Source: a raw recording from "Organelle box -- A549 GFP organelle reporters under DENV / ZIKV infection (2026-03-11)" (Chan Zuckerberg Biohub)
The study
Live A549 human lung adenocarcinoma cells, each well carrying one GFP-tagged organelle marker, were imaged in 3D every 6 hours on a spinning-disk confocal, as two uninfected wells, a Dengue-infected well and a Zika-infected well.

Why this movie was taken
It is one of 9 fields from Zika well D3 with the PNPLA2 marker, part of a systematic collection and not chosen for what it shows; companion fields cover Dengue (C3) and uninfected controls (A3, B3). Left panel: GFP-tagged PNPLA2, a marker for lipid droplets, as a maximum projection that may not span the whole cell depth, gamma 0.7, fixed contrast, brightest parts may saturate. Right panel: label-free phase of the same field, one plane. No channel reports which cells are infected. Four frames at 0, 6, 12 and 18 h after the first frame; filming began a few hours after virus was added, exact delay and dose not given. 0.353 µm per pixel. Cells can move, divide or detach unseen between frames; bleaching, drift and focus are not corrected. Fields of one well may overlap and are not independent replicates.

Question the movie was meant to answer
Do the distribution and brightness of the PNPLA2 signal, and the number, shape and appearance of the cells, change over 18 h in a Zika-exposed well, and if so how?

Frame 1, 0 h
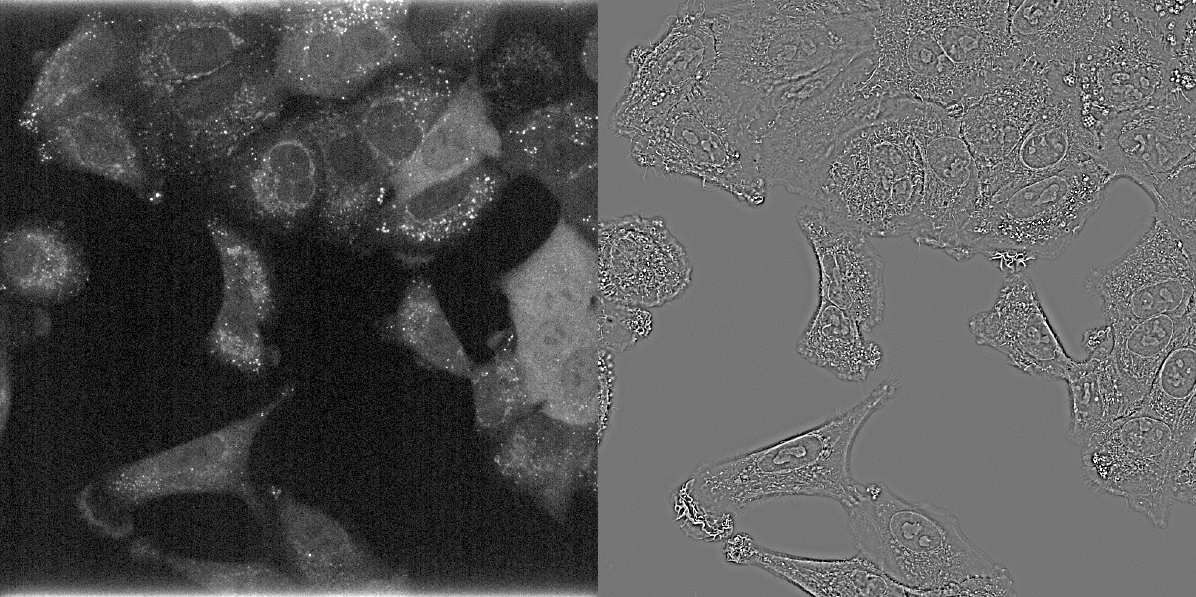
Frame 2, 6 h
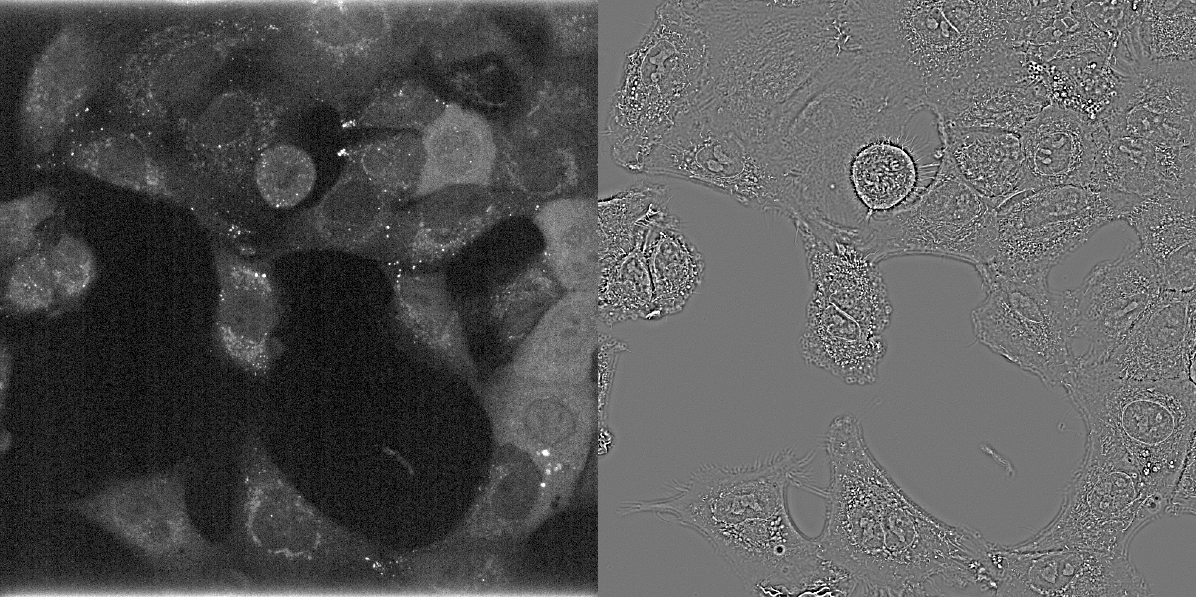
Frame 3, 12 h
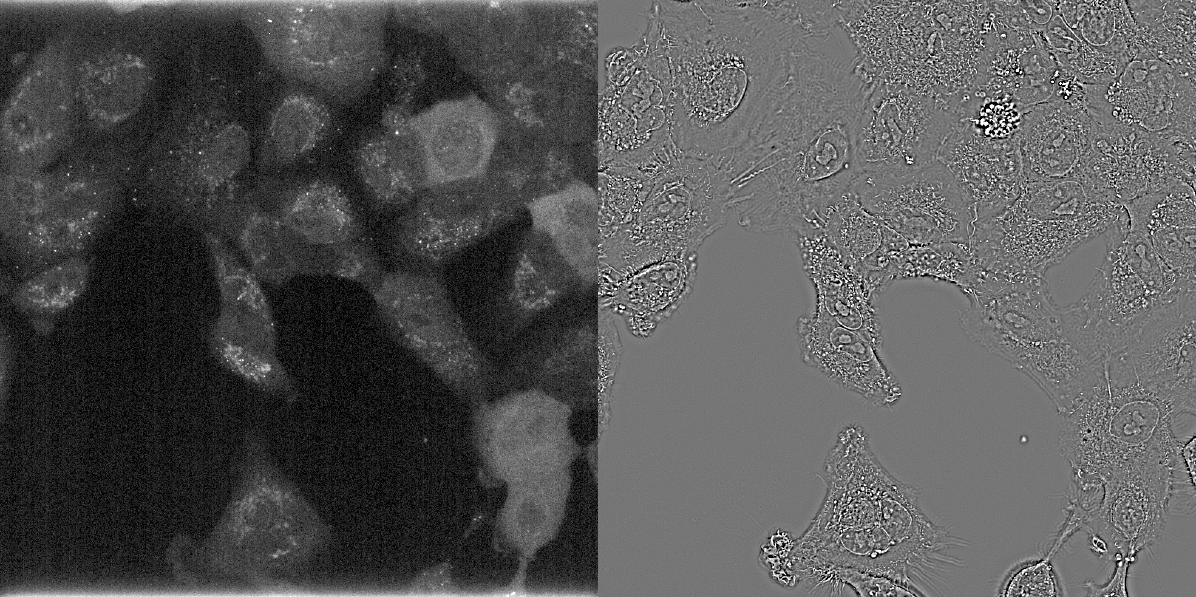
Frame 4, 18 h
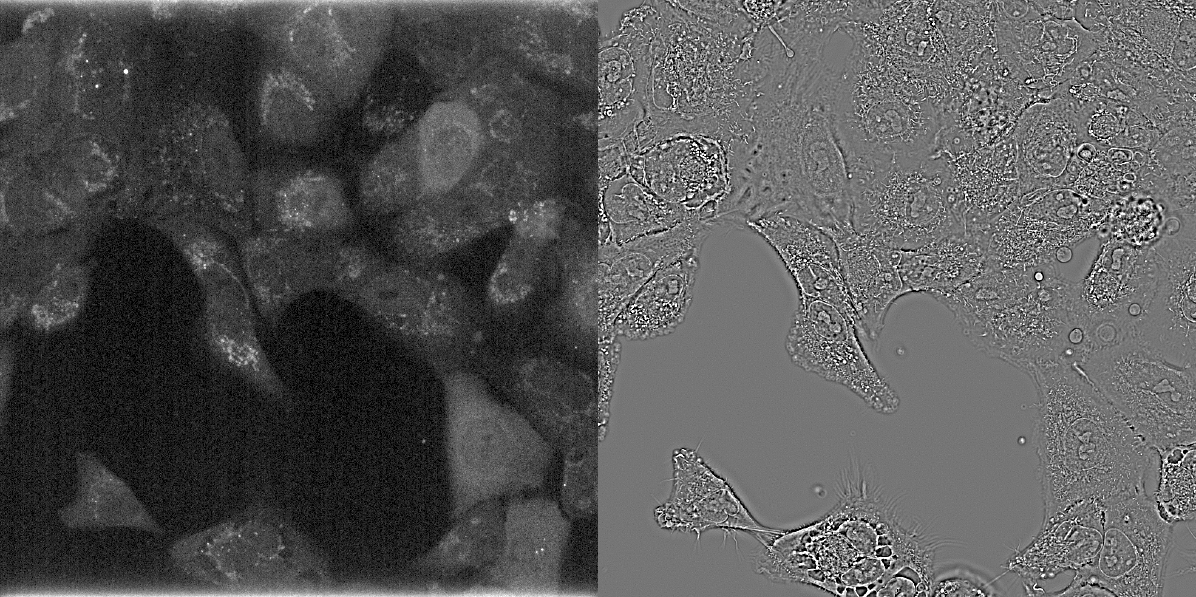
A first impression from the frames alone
Granular perinuclear body appears first, large clear vacuoles follow in the same cell. Frames: no distinct body is seen at 6 h. At 12 h a finely granular body indents the nuclei, and at 18 h smooth-walled clear compartments ring both nuclei and body, with PNPLA2 squeezed into strands between them. Knowledge: Zika gathers ER into perinuclear replication compartments and can cause ER-derived vacuolation. Inference: this order may be one cell passing from replication-compartment assembly to vacuolation within about 6 h. The body survives the vacuolation, so the two are distinct compartments. Endolysosomal swelling or general stress is not excluded.

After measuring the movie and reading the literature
Zika-well cell: granular body precedes clear vacuoles
In one Zika-exposed lung cell, a round grainy body pressed against the nuclei was present at 12 hours and clear bubble-like spaces surrounded nuclei and body 6 hours later, possibly a virus factory followed by the swelling that Zika is already known to cause, though no viral or organelle marker tested this.

What was not testable comes first: no channel shows infection, ER, lysosomes or viral protein, there is one Zika well, and frames are 6 h apart. What the structures are is therefore inference.

The sequence itself is in the pixels. At 6 h the lower cell has two touching nuclei and a loose granular apex. At 12 h a round granular body, about 13 x 10 um by hand, sits against nuclei that bend around it. At 18 h the same two nuclei and body are ringed by smooth, bright-walled dark compartments. Phase texture in the body (SD 49, then 60) exceeds that of the nuclei (31-40, then 39-51). PNPLA2 is low in two vacuoles (47, 50), but not in a third (59) or in the lobed left one (63), and the body is not distinct in PNPLA2. The 12 to 18 h link is strong, the 6 to 12 h link probable; a neighbour already had such a body at 6 h.

The order is clear in 1 of 3 traced cells. A ZIKV_6 cell probably repeats it, but with one crescent that may be a cleft. A ZIKV_4 cell keeps its body to 18 h without vacuoles. The separate features are commoner in the Zika well: body in 10 of 12 shuffled quadrants against 1 of 4 Dengue and 0 of 8 uninfected; vacuole-like compartments in 6, 0 and 0. This blinding was partial and quadrants are not replicates. Automated counts rise at 18 h in ZIKV_5 (0, 1, 1, 13) and ZIKV_6 (0, 1, 2, 12), not in ZIKV_4 (5, 2, 1, 5) or the controls, yet about half the hits come from one cell per field, others from debris, and none from the possible ZIKV_6 repeat.

The phase panel is one reconstructed plane, so an earlier vacuole out of plane could be missed; the GFP projection blurs PNPLA2-poor spaces. Neither readily makes a ring of walled compartments.

The likeliest account is a perinuclear replication compartment followed by Zika vacuolation. Published compartments are perinuclear, 50-300 um2 and increase from 16 h, and are toroidal beside the nucleus. ER-derived vacuoles and paraptosis-like death are in print, as cited in a check. Aggresomes, swollen endolysosomes and gaps remain open.

The record reports none of this. Nearest opened paper: PMC10754076, which follows the compartment live but returned no vacuole passage. What remains new is one clear label-free cell showing both, which does not establish a rule. The search was short and the key vacuolation paper could not be opened.

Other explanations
1. Infection- or stress-induced aggresome/centrosomal organelle cluster: compatible with the same body; a 2026 abstract links asymmetric ZIKV vesicle clusters in A549 to aggresomes. About 20%.
2. Normal juxtanuclear Golgi/mitochondrial cluster: granular perinuclear material is in all wells and the Dengue field has a similar notch; against, 0/8 uninfected quadrants. About 12%.
3. Vacuoles are swollen endolysosomes or macropinosomes: not excluded without markers. About 30%.
4. Clefts or gaps between overlapping cells: likely for some large crescents, perhaps the ZIKV_6 one, and for a Dengue gap; less likely for the several small polygonal compartments inside the target's outline. About 15%.
5. Image formation. The phase panel is one plane of a reconstruction, so a vacuole or body outside that plane at an earlier time would be missed, and the 18 h cell looks thicker; dark interiors beside bright walls can be exaggerated by the reconstruction. This could shift the apparent onset but hardly creates a ring of walled compartments. GFP is a maximum projection, which fills PNPLA2-poor spaces from above and below and so weakens the PNPLA2 test. About 7% that the order is produced this way.
6. Tracking swap between 6 and 12 h: about 15%; it would remove the onset of the body in this cell, not the 12 to 18 h order.

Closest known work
Nearest opened: PMC10754076 (opened, passages): live super-resolution of ER in ZIKV-infected HeLa; ER clusters converge into perinuclear main replication compartments of 50-300 um2, rising from 16 hpi, also in Dengue. Same: kind of body, place, size. Differs: ER marker and proven viral proteins; no vacuole match in the passages returned.
PMC13517270 (opened, passages): ZIKV compartment is toroidal next to the nucleus, recruits ER; NS3 alone builds a similar one. No vacuole passage returned.
PMC9555206 (opened, passages): ZIKV vacuoles in neural progenitors increase by 72 h; cites Monel 2017 EMBO J (massive ER-derived vacuolization, paraptosis-like death). Monel was not in the open collection, so it is known here only through this paper.
PMC8699624 (abstract only): toroidal ZIKV viroplasm organised by microtubules.
PMC13288479 (term search without match; abstract opening): ZIKV vesicle clusters on one side of the nucleus in A549, linked to aggresomes.
A recalled id for Cortese 2017 was not in the open collection.
Left as new: only the label-free view of body and then vacuoles in one living cell, n = 1 clear.

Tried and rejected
First dark-compartment detector counted 58-252 objects in every movie, controls included; rejected as non-specific. Three stricter settings are all reported; the 18 h rise in ZIKV_5 and ZIKV_6 holds in each but comes from few cells plus debris. GFP in the lowest vacuoles rejected for the edge artefact. The right-edge and upper-left vacuolated cells of the main movie could not be traced back. Blinding was imperfect because I had seen the unshuffled frames first.

